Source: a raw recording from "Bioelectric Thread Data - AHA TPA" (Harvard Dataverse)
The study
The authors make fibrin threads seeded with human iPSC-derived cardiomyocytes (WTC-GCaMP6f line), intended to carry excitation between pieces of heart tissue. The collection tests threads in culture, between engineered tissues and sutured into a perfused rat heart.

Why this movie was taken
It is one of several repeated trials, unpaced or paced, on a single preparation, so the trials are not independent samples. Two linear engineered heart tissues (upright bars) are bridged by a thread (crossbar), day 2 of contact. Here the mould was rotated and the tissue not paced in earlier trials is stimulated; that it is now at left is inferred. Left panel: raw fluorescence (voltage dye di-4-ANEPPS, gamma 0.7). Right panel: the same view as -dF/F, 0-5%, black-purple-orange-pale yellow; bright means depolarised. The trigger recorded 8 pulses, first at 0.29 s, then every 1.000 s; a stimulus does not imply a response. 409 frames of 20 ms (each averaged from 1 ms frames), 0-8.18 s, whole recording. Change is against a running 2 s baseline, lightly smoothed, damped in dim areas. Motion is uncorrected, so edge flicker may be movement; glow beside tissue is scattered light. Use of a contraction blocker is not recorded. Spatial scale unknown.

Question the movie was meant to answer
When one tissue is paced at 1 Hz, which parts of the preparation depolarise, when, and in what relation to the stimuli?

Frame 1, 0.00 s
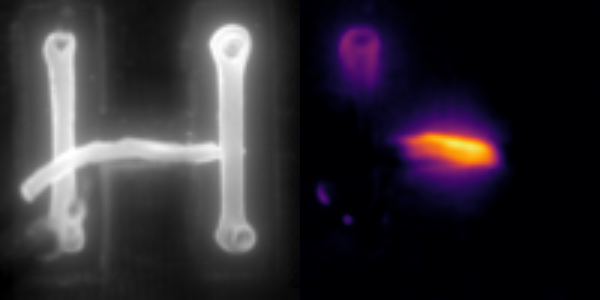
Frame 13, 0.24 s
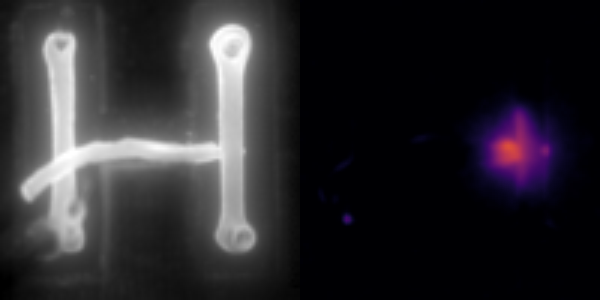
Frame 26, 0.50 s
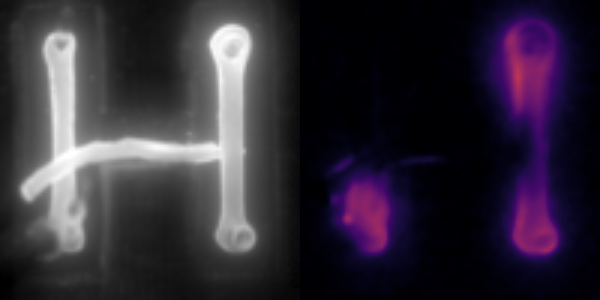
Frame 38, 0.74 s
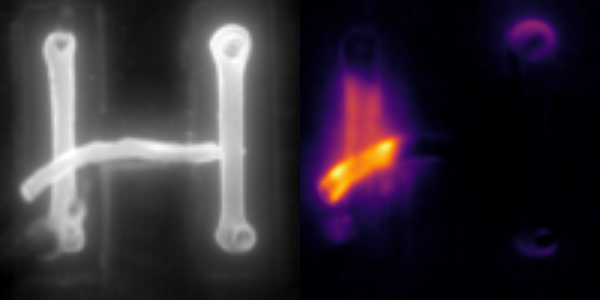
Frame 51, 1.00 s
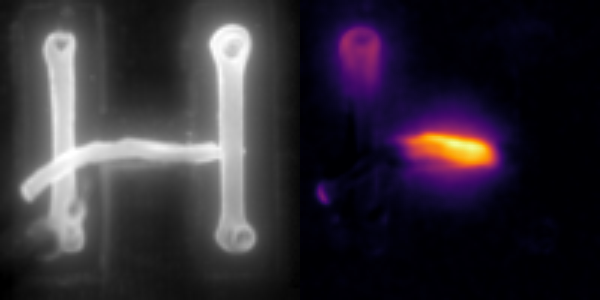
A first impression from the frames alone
The thread ignites from a small patch at the strip's outer edge rather than along the whole overlap. Seen: the first strong thread signal is a spot toward the free end of the overlap (0.68, 2.65, 3.65, 4.67, 6.66 and 7.70 s). The side facing the bridge brightens later (0.74 s). The site repeats from beat to beat even though the thread touches the strip across its whole width. Inference: functional coupling after two days may be focal, so the beat must first cross the overlap before entering the bridge, which adds delay. The strip's own slanted front or uneven dye signal could also favour that side.

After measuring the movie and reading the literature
Thread's "ignition spot" is mostly a brightness effect
The bright spot that seems to start each beat in the thread repeats in all 23 responding beats, but it is mainly where the signal is largest: once amplitude is normalised, the thread lights almost together across its contact with the heart strip, slightly earlier on the side where the strip's own wave arrives first.

What could not be tested comes first: there is no second preparation, no 1 kHz or depth-resolved data here, and no histology of the contact. The strip beneath the thread is hidden. The mechanism of coupling is therefore open.

The paced left strip carries each beat upwards to a thread lying obliquely across it. The first reader saw the thread start from a spot at the strip's outer edge and suggested focal coupling.

The spot is there. In 23 of 23 responding beats of three movies the first upper-edge point to exceed 3.3% lies at x=12-15, on the free-end side of the strip. But this is where the thread's percent signal is large, 4.6% at peak against 3.6% over the strip. With each pixel scaled to its own peak, the earliest activation moves to x=18-20, over the strip, in 23 of 23 beats. The apparent ignition site is largely an effect of fixed contrast, with a possible contribution from edge movement.

A side bias survives: the outer overlap leads the inner by 16-20 ms. The strip's own front leads on the same side, by 13-17 ms just above the thread and 36-39 ms below it in the main movie. The thread may inherit this order, although the larger lag below does not match it closely.

The strongest test is the gradient. A point entry should cross the overlap at the thread's own pace, 6.9-8.0 ms per pixel in the bridge; the overlap shows 2.0-2.7, in 23 of 23 beats. When the beat comes along the thread instead, the same overlap shows 8.3-10.4 in 17 of 17 beats of three movies. That control is not matched for strip light, which is nearly simultaneous only in the forward direction. Simulated focal waves mixed with strip light can look flat at half-peak but remain at 5.8-7.6 at higher thresholds, where 1.7-2.3 is observed; a two-component fit gives 1.3-2.0. Broad pick-up is the simplest reading (inference, about 65%). A patch several pixels wide or a deep entry point is not excluded.

One lead remains. The strip just beyond the thread fires at about 310 ms, before the thread's upper edge, axis and lower edge at 355, 376 and 387 ms, though the beat comes from below. Scattered strip light could produce this.

The dataset record claims propagation through the bridge but names no entry site. No source paper was found. The nearest paper opened, on cardiomyocyte-seeded fibrin microthreads, measures conduction along threads only. The result is mainly a correction to a visual impression in one preparation.

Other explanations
1. Focal coupling at the strip's outer edge (first reader). FOR: the earliest normalised site is x=18-20 in 23/23 beats and activation spreads both ways from it. AGAINST: a surface point entry should give about 8 ms/px across the overlap; 2.0-2.7 is seen in 23/23, and the strip leads on that side anyway. A small deep entry is not excluded. About 20%.
2. Capture from the far (upper) side. FOR: the strip just above fires at about 310 ms, the thread upper edge at 355, axis at 376 and lower edge at 387 ms (x=19), although the wave came from below. AGAINST: upper-edge pixels mix with light from the strip just above; the hidden strip and contact depth were not measured. About 22%, and compatible with broad pick-up.
3. Artefact of scaling and motion with no side bias at all. FOR: amplitude and motion. AGAINST: a 16-20 ms bias survives normalisation in 23/23 beats. About 10%.
The readings overlap, so these figures do not sum to 100%.

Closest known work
PMC6004416 (opened, passages), nearest: cardiomyocyte-seeded fibrin microthreads. Same kind of thread; it measures conduction along threads (3.69 to 24.26 cm/s, day 7 to 21), not entry from another tissue.
PMC12477673 (opened, passages): small engineered heart tissues implanted in rabbit heart show intermittent coupling with delays averaging about 90 ms, attributed to field effects. Same theme of early coupling between two tissues; hours after grafting, and no entry-site map in the passages read.
PMC12089142 (opened, passages): at Purkinje-muscle junctions only some contacts are active, attributed to source-sink mismatch. Closest model for focal coupling, in native tissue; the flat overlap gradient here gives no support for applying it.
PMC4164003 (abstract only): light scattering distorts recorded upstrokes; relevant to blending.
PMC7523067 (abstract only): optical mapping of stem-cell grafts in injured hearts; no thread overlap.
Left as new: only the description of how this one overlap is activated; no new phenomenon is claimed.

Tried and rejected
Saturation as the whole cause: unlikely, 40 pixels of the main movie reach the ceiling, though upper-edge spot pixels are near it. Motion as the whole cause: unlikely, edge shifts are under 0.07 px, but they may produce the faint early sliver at frames 24-28. Beat-to-beat chance: rejected, 23/23.
First blending test, read at 50% of peak only, was not decisive: strip light of 1.7-2.5% flattened a focal gradient to 1.4-4.8. A low early level (0.5-0.8% at 300 ms) does not rule out late strip light, so it was repeated with later strip times and higher thresholds and a two-component fit; these disfavour blending but rest on template shapes taken from elsewhere in the tissue.
Processing: 20 ms averaging, light spatial smoothing and the running baseline could blur fine timing and hide a small focus. They apply equally to the bridge and the opposite-direction movies at the same frame time (043, 037), where steep gradients are seen; 035 has 30 ms frames.
Strip entry in the opposite direction: in 043 the strip fires about 130 ms after the thread above it, first near its middle (x about 79-83) rather than clearly at its outer edge; mixed light limits this.

